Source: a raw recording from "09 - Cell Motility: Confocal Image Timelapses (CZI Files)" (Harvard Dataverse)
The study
Live cells carrying a constitutive red reporter were imaged hourly in hydrogels (3D culture inferred) to track motility. Species, cell type and gel composition are not stated. Conditions are Control, Stiff and CondMed, inferred from names to mean untreated, gel stiffening and conditioned medium; each has three gels and three fields per gel, filmed in four sessions.

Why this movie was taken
It is one routine recording of that set, not chosen for what it shows: Stiff, gel 2, field 2. Left (grey): red reporter, maximum projection of 27 confocal planes (nominal step 5.67 µm). Right: the same signal in red over brightfield (grey, middle plane only), used to track gel drift. 9 frames, 1 h apart, labelled hours 37-45 (file clocks suggest about 2 h later); hour 0 and treatment timing and dose are unknown. Field 639 µm, 1.07 µm/pixel. Contrast is fixed within the movie and the brightest parts saturate. Drift is uncorrected: motion shared by the whole field is gel or stage drift. Cells can brighten or fade by moving into or out of the imaged depth; brightfield also shows objects outside it.

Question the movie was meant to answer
Do individual cells move or change shape over these hours, apart from any motion shared by the whole field?

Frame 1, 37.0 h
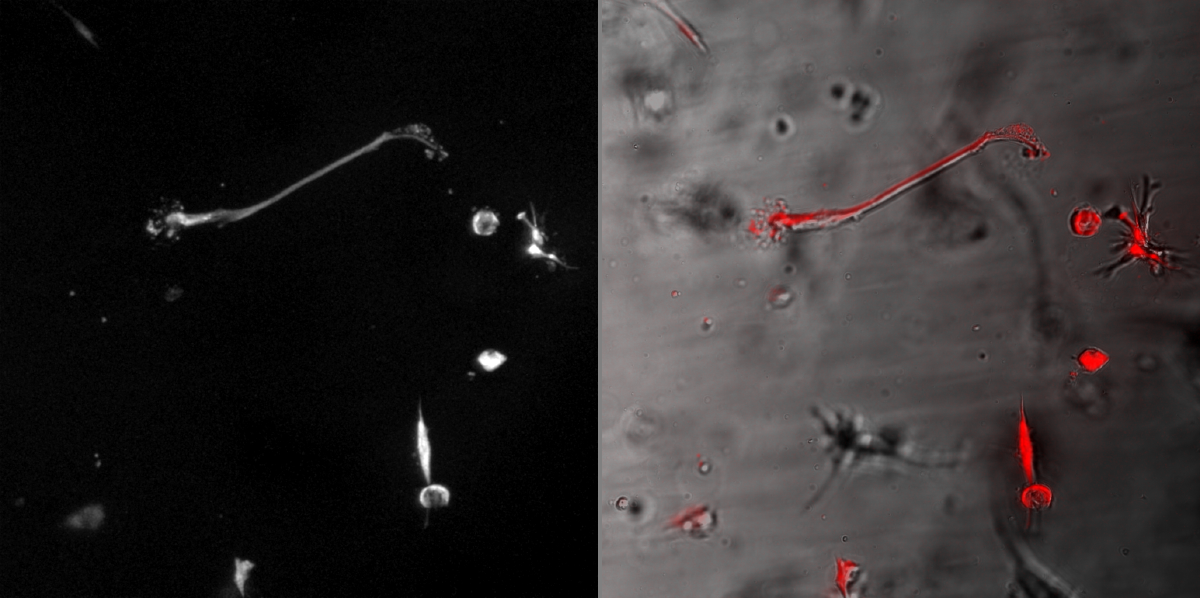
These cells live inside a hydrogel that both supports and confines them. In comparable 3D cultures, a cell advances by extending actin-rich protrusions, gripping the matrix through adhesions and contracting its body with actomyosin, and in dense gels it often has to degrade or deform the network first. A stiffer gel can strengthen grip but also trap cells. This Stiff-condition recording asks whether cells still travel or reshape. The constitutive reporter marks cell bodies, so its brightness does not measure motility.

At 37 h the cells hold very different shapes. One has stretched to roughly 330 µm, with a narrow shaft and beaded, lobed ends; the beading could be blebbing, fragmentation or branching tips, and a single frame cannot say whether it is one cell. A branched cell sends out several thin processes, more complete in brightfield than in reporter. A spindle-shaped cell tapers to a point and meets a round, bright-rimmed cell at its other end, perhaps by contact or only by overlap in the projection. Another round cell, isolated in reporter although a process of the branched cell ends beside it in brightfield, and a compact, slightly pointed one show little extension; they may be confined, unspread, dividing or dying. The branched cell seen only in brightfield probably lies outside the confocal depth or lacks reporter. Movement cannot yet be judged.

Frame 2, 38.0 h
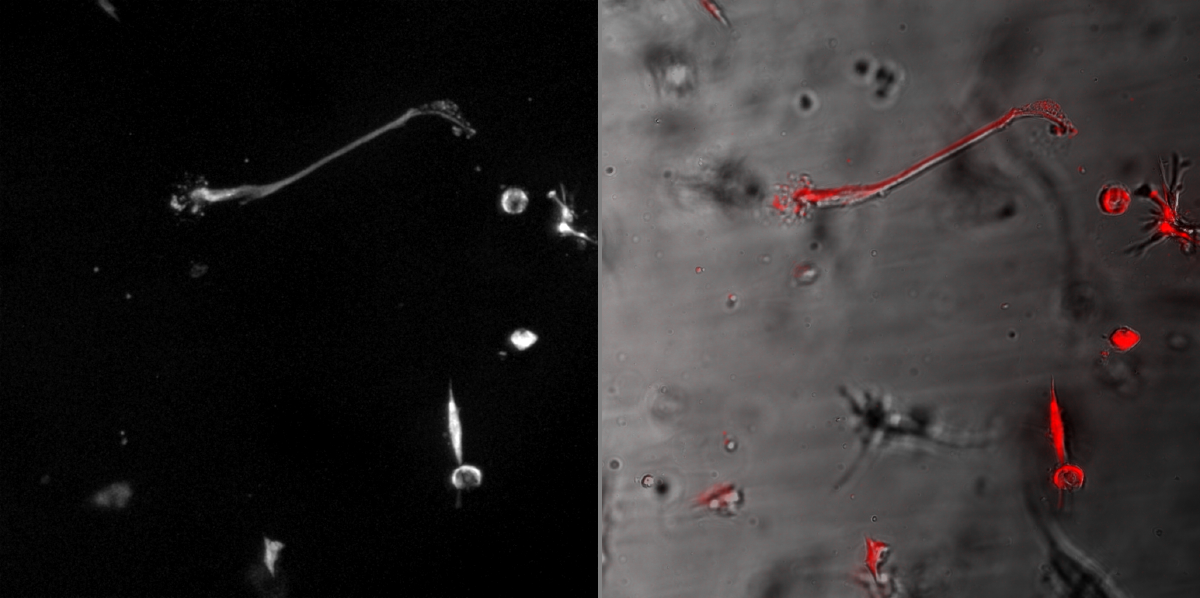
The gel, rather than the cells, accounts for nearly all the movement this hour. Reporter-positive cells, the branched cell seen only in brightfield and the small debris all shift the same way by roughly 40 µm. The shift differs by a few micrometres across the field, so the gel may also be tilting or deforming slightly. No cell clearly outpaces it.

The cells largely hold their shapes. The long cell keeps its span, bend and beaded ends, which argues against vigorous blebbing or rapid breakup, although blebs that formed and retracted between hourly frames would be missed. The branched cell keeps the processes still in view, and the spindle stays lined up against its round neighbour, but shared drift cannot show that they adhere. The isolated round cell has neither spread nor divided. Mitotic rounding often lasts about an hour or less in other cells, so division is now somewhat less likely than confinement or poor health. Matrix resistance could explain this stasis, but one field cannot attribute it to stiffness.

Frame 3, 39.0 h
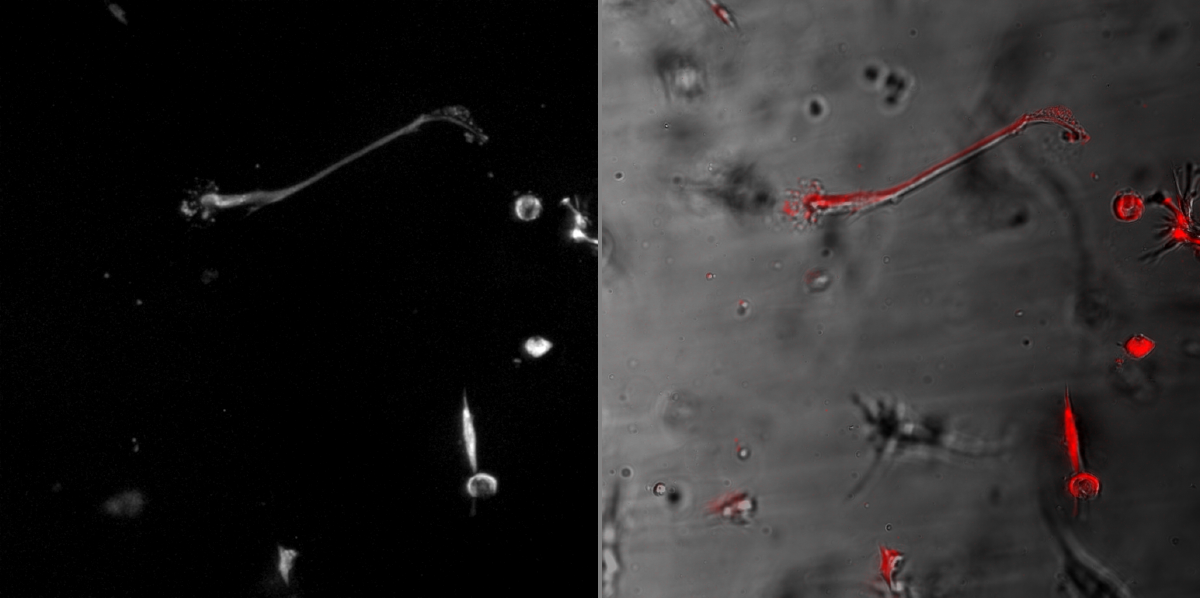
The gel is still carrying the cells, but more slowly: cells and debris move together by roughly 12-18 µm, against about 40 µm the hour before. The shift is a few micrometres larger on the side with the round and spindle cells, and nearby debris shares that difference. This fits slight gel expansion or uneven drift. The long cell's slight gain in end-to-end length is no greater than this, so it need not be active extension.

No cell clearly migrates, but the long cell does change locally: a small knob on its flank, beside the swelling near its thicker end, has become a thin, pointed spur roughly 15 µm long. This looks like a short side protrusion, and brightfield suggests the same structure, though a slight change in depth could have brought an existing process into view. The compact cell keeps its outline and point. The isolated round cell is still undivided two hours on, further weakening the case for mitosis. The spindle and its round neighbour keep their alignment, and a thin process persists beyond the round cell, roughly in line with the spindle; it could belong to either cell. Overall form is stable, which does not say whether the other cells are healthy and confined or inactive.

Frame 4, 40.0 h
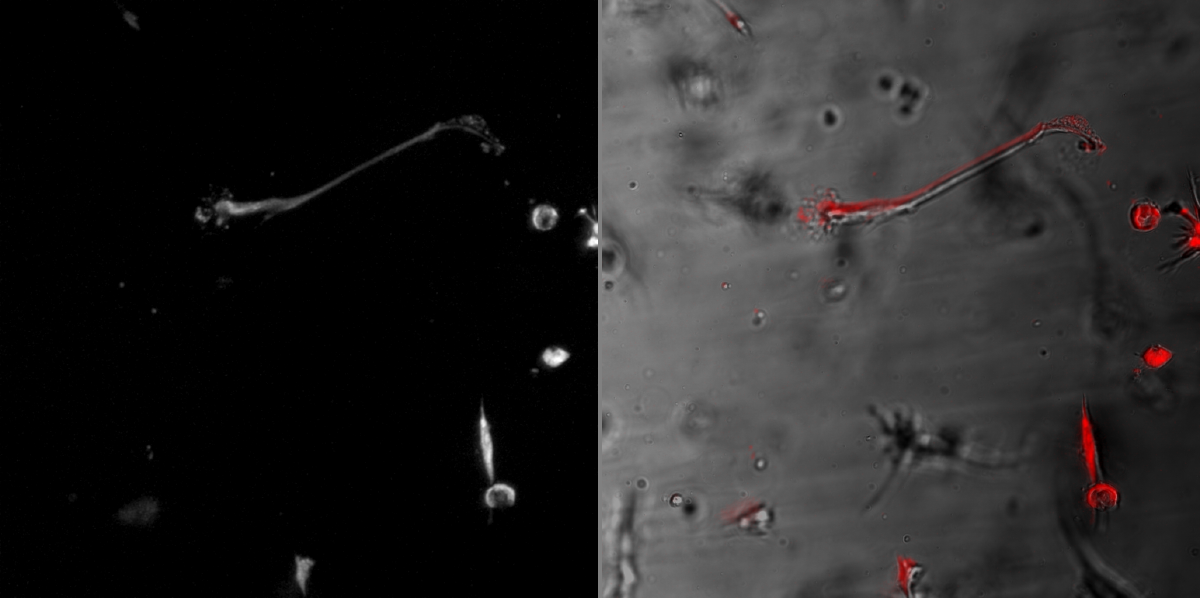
The cells remain anchored in place within the gel, and drift again explains their displacement. Cells and nearby debris move together by roughly 17-22 µm, slightly more than last hour, so the slowing seen then did not continue. The shift is again a few micrometres larger on the side with the round and spindle cells, consistent with uneven gel movement.

The long cell keeps its span and bend. The thin spur on its flank persists for a second hour, so it was not a one-frame flicker. Small beads at the cell's ends change in detail, which could be slow surface remodelling or a slight change in depth. The compact cell keeps its size, although its blunt end looks more angular in brightfield. That may be minor cortical change with no net advance, though tilt remains possible.

The spindle keeps its length and its place against the round neighbour. The isolated round cell, undivided after three hours, still shows a reporter-rich rim around a dimmer interior. That could be cytoplasm around a nucleus or vacuole, and does not establish viability.

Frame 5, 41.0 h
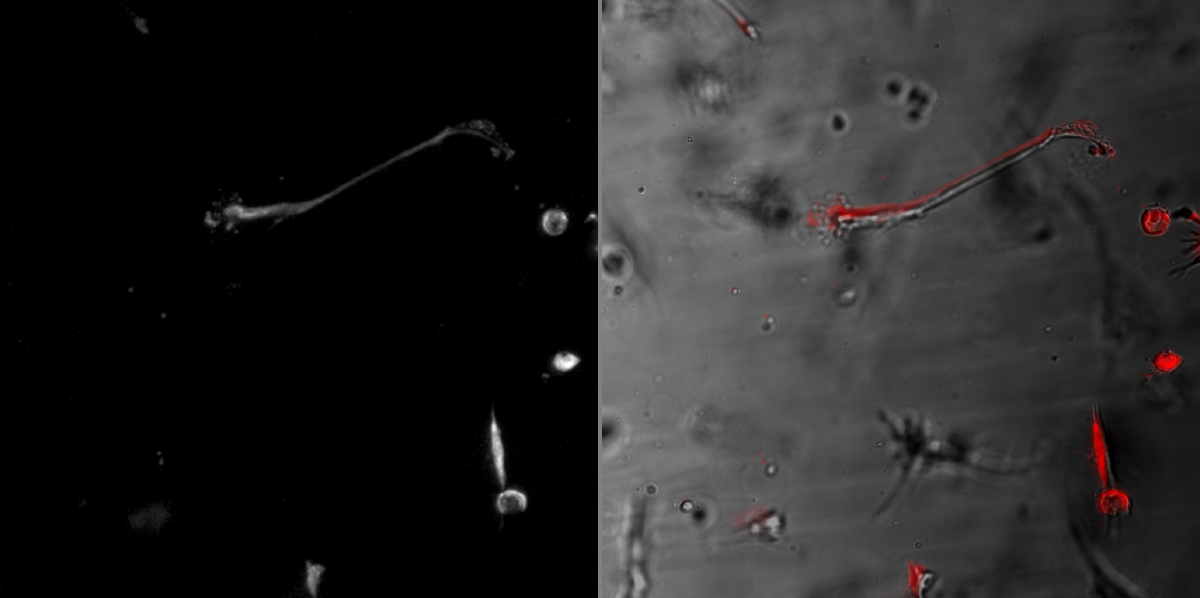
The cells stay held in the gel, with no measurable migration this hour. Cells and debris move together by roughly 11-14 µm, less than last hour, so drift has slowed again. The branched cell's body has now been carried out of view, leaving only its processes, which is not a retraction.

The long cell keeps its span and bend, so neither end has advanced or been pulled in. Its flank spur stays thin and pointed for a third hour. The beads at its ends shift in detail again without spreading along the shaft, which argues against progressive fragmentation. The isolated round cell keeps its size, but the reporter looks patchier across its interior and less confined to the rim. Cytoplasm may have rearranged around a nucleus or vacuole, or the cell may have turned slightly.

The compact cell keeps its point and the dim notch on one flank that earlier hours also show, so the notch is a standing feature rather than a new contour change. Its small reporter-positive neighbour keeps its distance; it may be a shed fragment, but no release was seen. The spindle and its round partner remain aligned.

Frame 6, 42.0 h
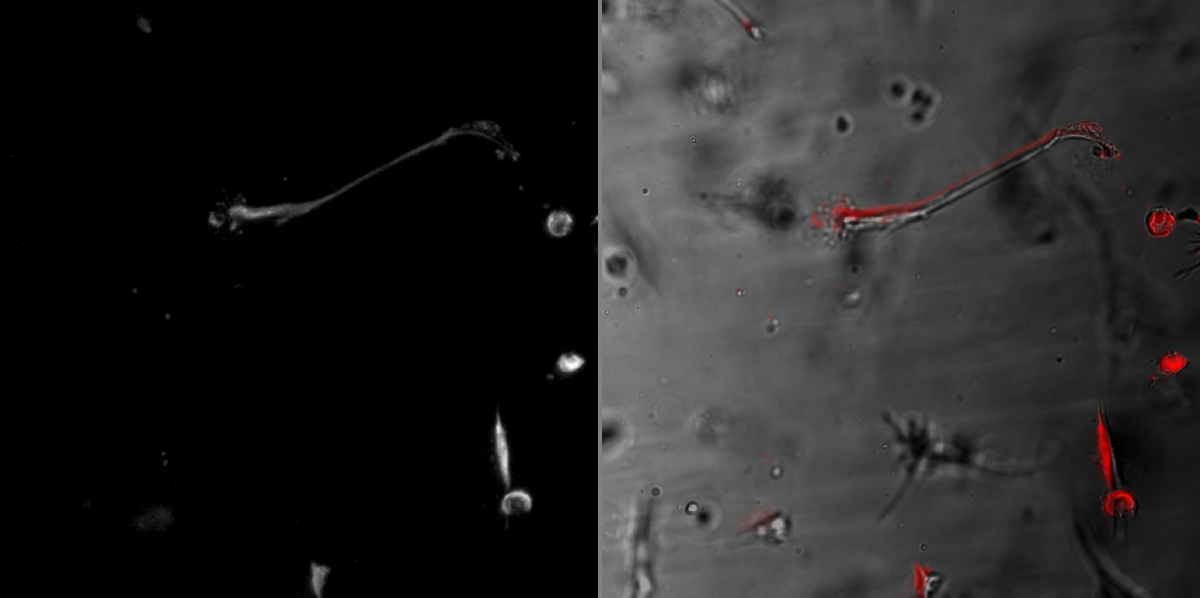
The cells remain held in the matrix, and the gel has slowed further: cells and debris shift together by only about 4-6 µm, less than half last hour's drift. With less shared motion to mask it, independent migration should be easier to see, yet no cell clearly outpaces the debris around it.

The long cell keeps its span and bend, its shaft is intact and beading has not spread. Its flank spur looks broader and blunter than last hour, so this small protrusion may be remodelling even though the cell goes nowhere; a slight turn could look similar. The reporter has dimmed since 37 h in every cell and in debris, so fading alone is not evidence of loss from the beaded ends. The faint, blurred cell has faded more than the rest, which fits its leaving the imaged depth.

The compact cell's flank notch persists while the cell gains no ground. Its small neighbour keeps its distance. The spindle and both round cells keep their sizes, and the isolated one is still undivided after five hours.

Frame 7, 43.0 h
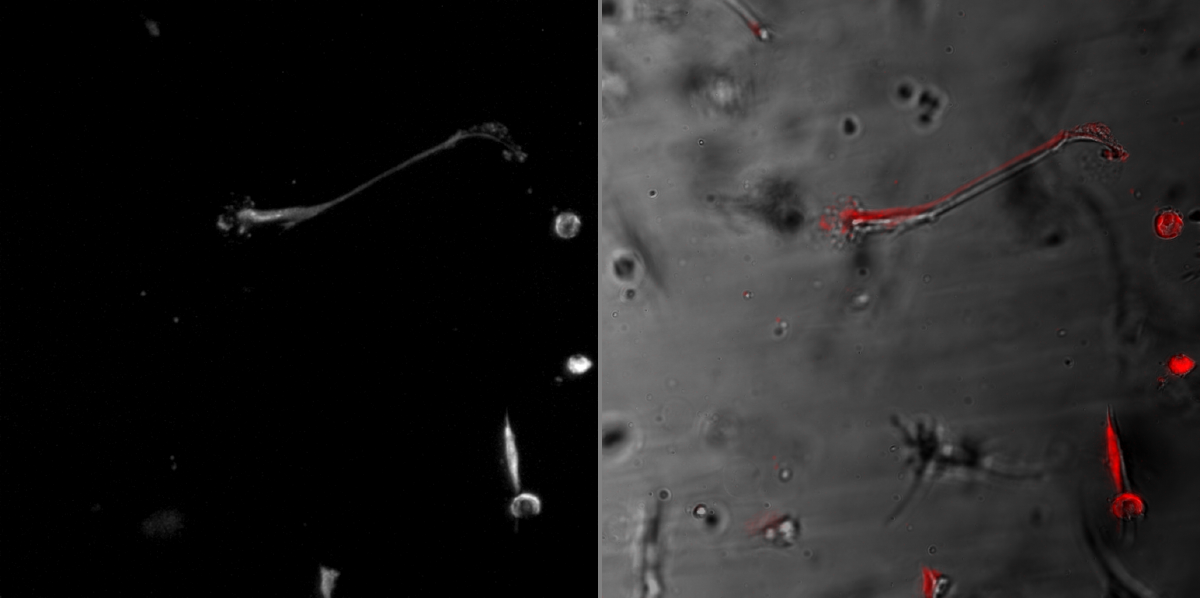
The cells stay fixed in the matrix while the gel carries them again: cells and debris move together by roughly 9-11 µm, about twice last hour's shift. Once that shared motion is allowed for, no cell shows clear migration. The branched cell's processes have now almost left the field through this drift, not by retraction.

The long cell keeps its span, bend and intact shaft, with beads still confined to its ends. Its flank spur remains broad and its tip looks split. Six hours without net extension or shortening suggest stable anchorage, and a changing spur would favour a cell that is still active over an inert one, though passive collapse or tilt could also alter it. The compact cell's flank notch remains, as at 37 h, which makes a lasting surface fold or depression more likely than a brief cortical fluctuation. Its small neighbour keeps its distance.

The spindle keeps its length and alignment with its round partner, and the thin process beyond that partner remains. The isolated round cell shows slight rearrangement of reporter along its rim and interior, but neither spreads nor divides.

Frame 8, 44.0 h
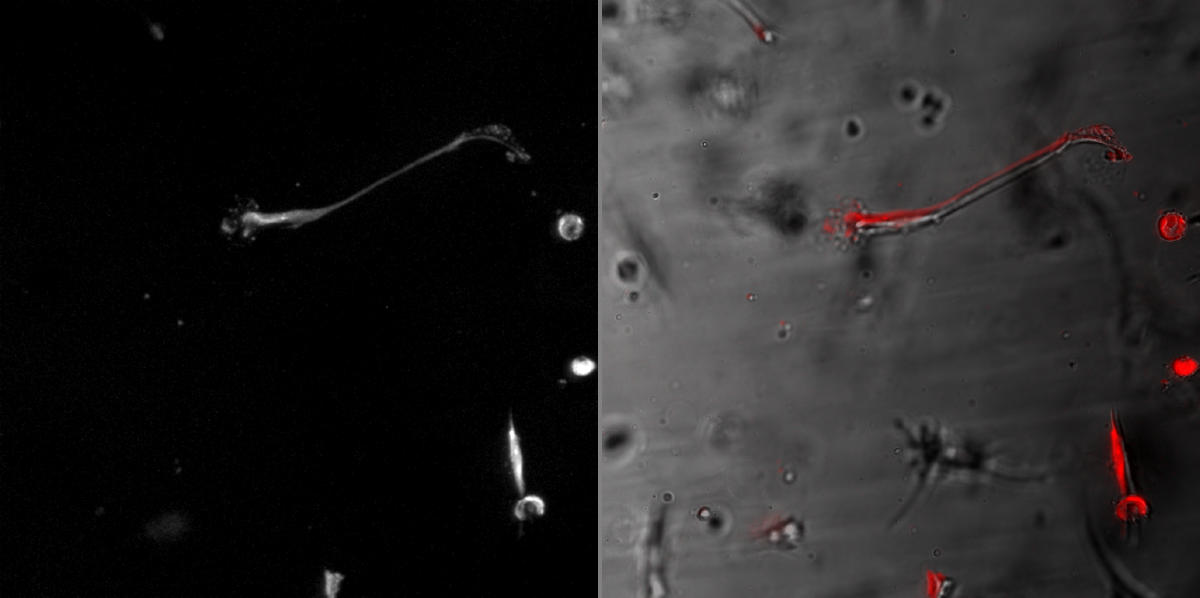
The cells remain lodged in the matrix, and the gel itself barely moves: cells and debris shift together by about 4-6 µm, roughly half last hour's drift. Against this nearly still background, no cell shows migration beyond the small differences in drift across the field.

The clearest change is in the round cell beside the spindle. Its reporter, already an incomplete arc, now forms a more open horseshoe, with a dimmer limb and a deeper gap on the side away from the spindle. Cytoplasm may be redistributing around a nucleus or vacuole, or the cell may have turned slightly. Its place at the spindle's end is kept, so there is no sign of detachment or spreading.

The long cell keeps its span, but its flank spur has shrunk back against the swelling. As reporter brightens again in most cells, the lobe at the same end does not recover, so it has lost signal relative to its neighbours, or moved deeper. The compact cell keeps its flank notch and looks slightly shorter and blunter at its point. The isolated round cell is still undivided after seven hours. Together these suggest small local rearrangement without locomotion.

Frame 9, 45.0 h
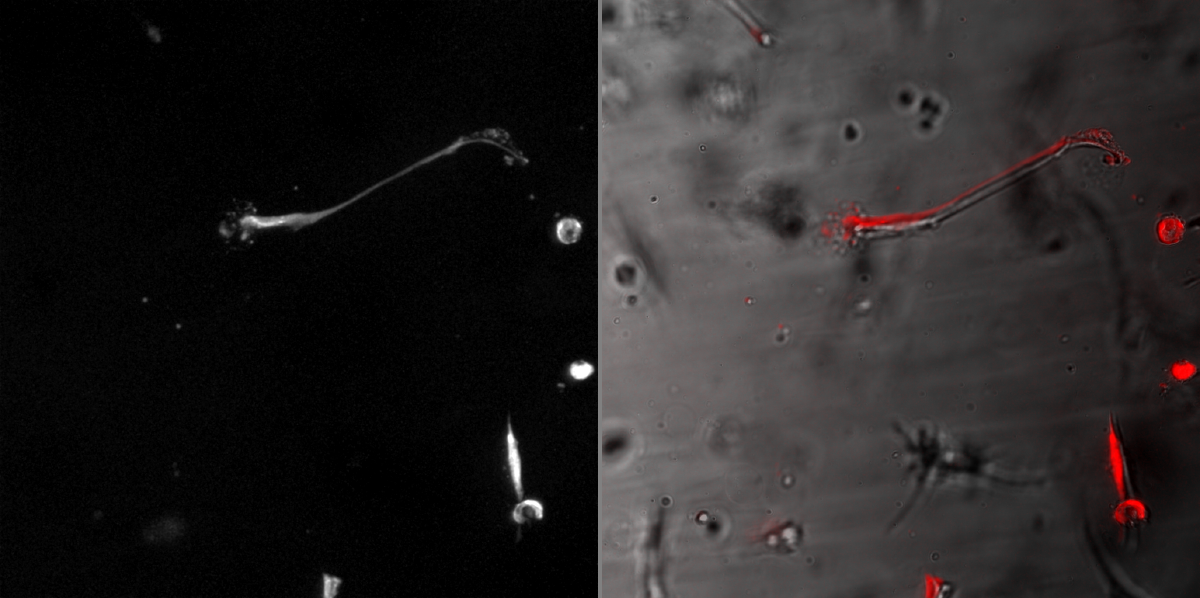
The cells end the recording as they began, held in the matrix with no detectable migration. Cells and debris shift together by only about 4-5 µm this hour, and no cell clearly outpaces its surroundings.

The round cell beside the spindle keeps its horseshoe of reporter for a second hour, so that arrangement is more than a one-frame fluctuation. Cytoplasm displaced around a large vacuole or nucleus would fit, as would a turned cell; neither is resolved here. The compact cell is now about 4-5 µm shorter and blunter than at 37 h, with its flank notch still present. It may be drawing in its taper, though tilt could also foreshorten it; the isolated round cell, measured the same way, has not shrunk.

The long cell keeps its span and beaded ends, but its flank spur has almost disappeared and one lobe has faded to a smooth, dim patch. The isolated round cell remains undivided after eight hours, making ordinary mitotic rounding unlikely; mitosis averages about 45 min in several mammalian lines (PMC5077699). Overall form is maintained with only small local changes. Confinement, stable anchorage or poor health could each explain this, and without controls or a viability marker stiffness cannot be singled out.

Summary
These cells sit in a hydrogel that anchors and confines them. In comparable 3D cultures, travel needs protrusion, adhesion, actomyosin contraction and often matrix degradation or deformation. Here, cells and debris were carried together by roughly 80-100 µm between 37 and 45 h. About 40 µm of this came in the first hour, and only about 4-6 µm per hour after 43 h. Landmarks also spread apart by about 3-4% in both directions, mostly before 41 h, so the gel probably swelled or stretched as it drifted.

Within that moving gel, cell arrangement and overall form largely persisted. The long cell's ends moved about 9 µm apart, as did debris beside them, so it was stretched with the gel rather than extending. A short spur on its flank appeared by 39 h, broadened at 42-43 h and was nearly gone by 45 h. The compact cell became about 4-5 µm shorter and blunter. The spindle stayed aligned with its round partner, whose incomplete arc of reporter opened further at 44-45 h. The isolated round cell neither spread nor divided. The branched cell was carried progressively out of view from 38 h. Reporter dimmed to about half by 42 h and recovered in nearly all cells and debris, and in Control fields too, so that swing is an imaging effect.

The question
Largely answered: no tracked cell migrated within the imaging plane. With drift and uniform gel stretch removed, every sharply imaged reporter-positive cell that stayed in view ended within about 3 µm of where the gel carried it. In one Control field, the same tracking picked up a rounded cell shifting about 8 µm against its surroundings. Motion along the optical axis could still be missed.

Shape changes were small and local: the long cell's spur (39-45 h), its thinning shaft, the compact cell's shortening (mainly 42-45 h) and the round partner's horseshoe (44-45 h). Depth or tilt could contribute to each. The Control fields checked also showed little travel, so this stasis cannot be attributed to stiffness or separated from poor health.

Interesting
1. The long cell's flank spur grows to about 15 µm, broadens and shrinks back while the cell goes nowhere. Brightfield suggests the same structure, so a real exploratory protrusion is likely, but a process tilting through the imaged depth is possible. Minute-scale 3D imaging with an actin or membrane label would tell. The lobe at the same end fades by 44-45 h; a viability or caspase dye would show whether it is dying debris.

2. The long cell's mid-shaft narrows from about 6 to 5 µm and ends with about half its starting reporter, while the swelling gains about half again. Cytoplasm may be moving out of the shaft into the swelling, or part of the shaft may be leaving the imaged depth. The growing offset between reporter and brightfield outline is not evidence for withdrawal, because debris shows it too. Deeper stacks with a volume dye would test this.

3. The spindle and its round partner keep their alignment despite the gel's displacement, and the partner's reporter opens into a wider horseshoe. They could be adherent, one connected cell, or simply embedded near each other. Alignment is certain, contact is not. High-resolution 3D imaging with membrane, junction and nuclear labels could show which, and whether a vacuole or nucleus fills the gap.

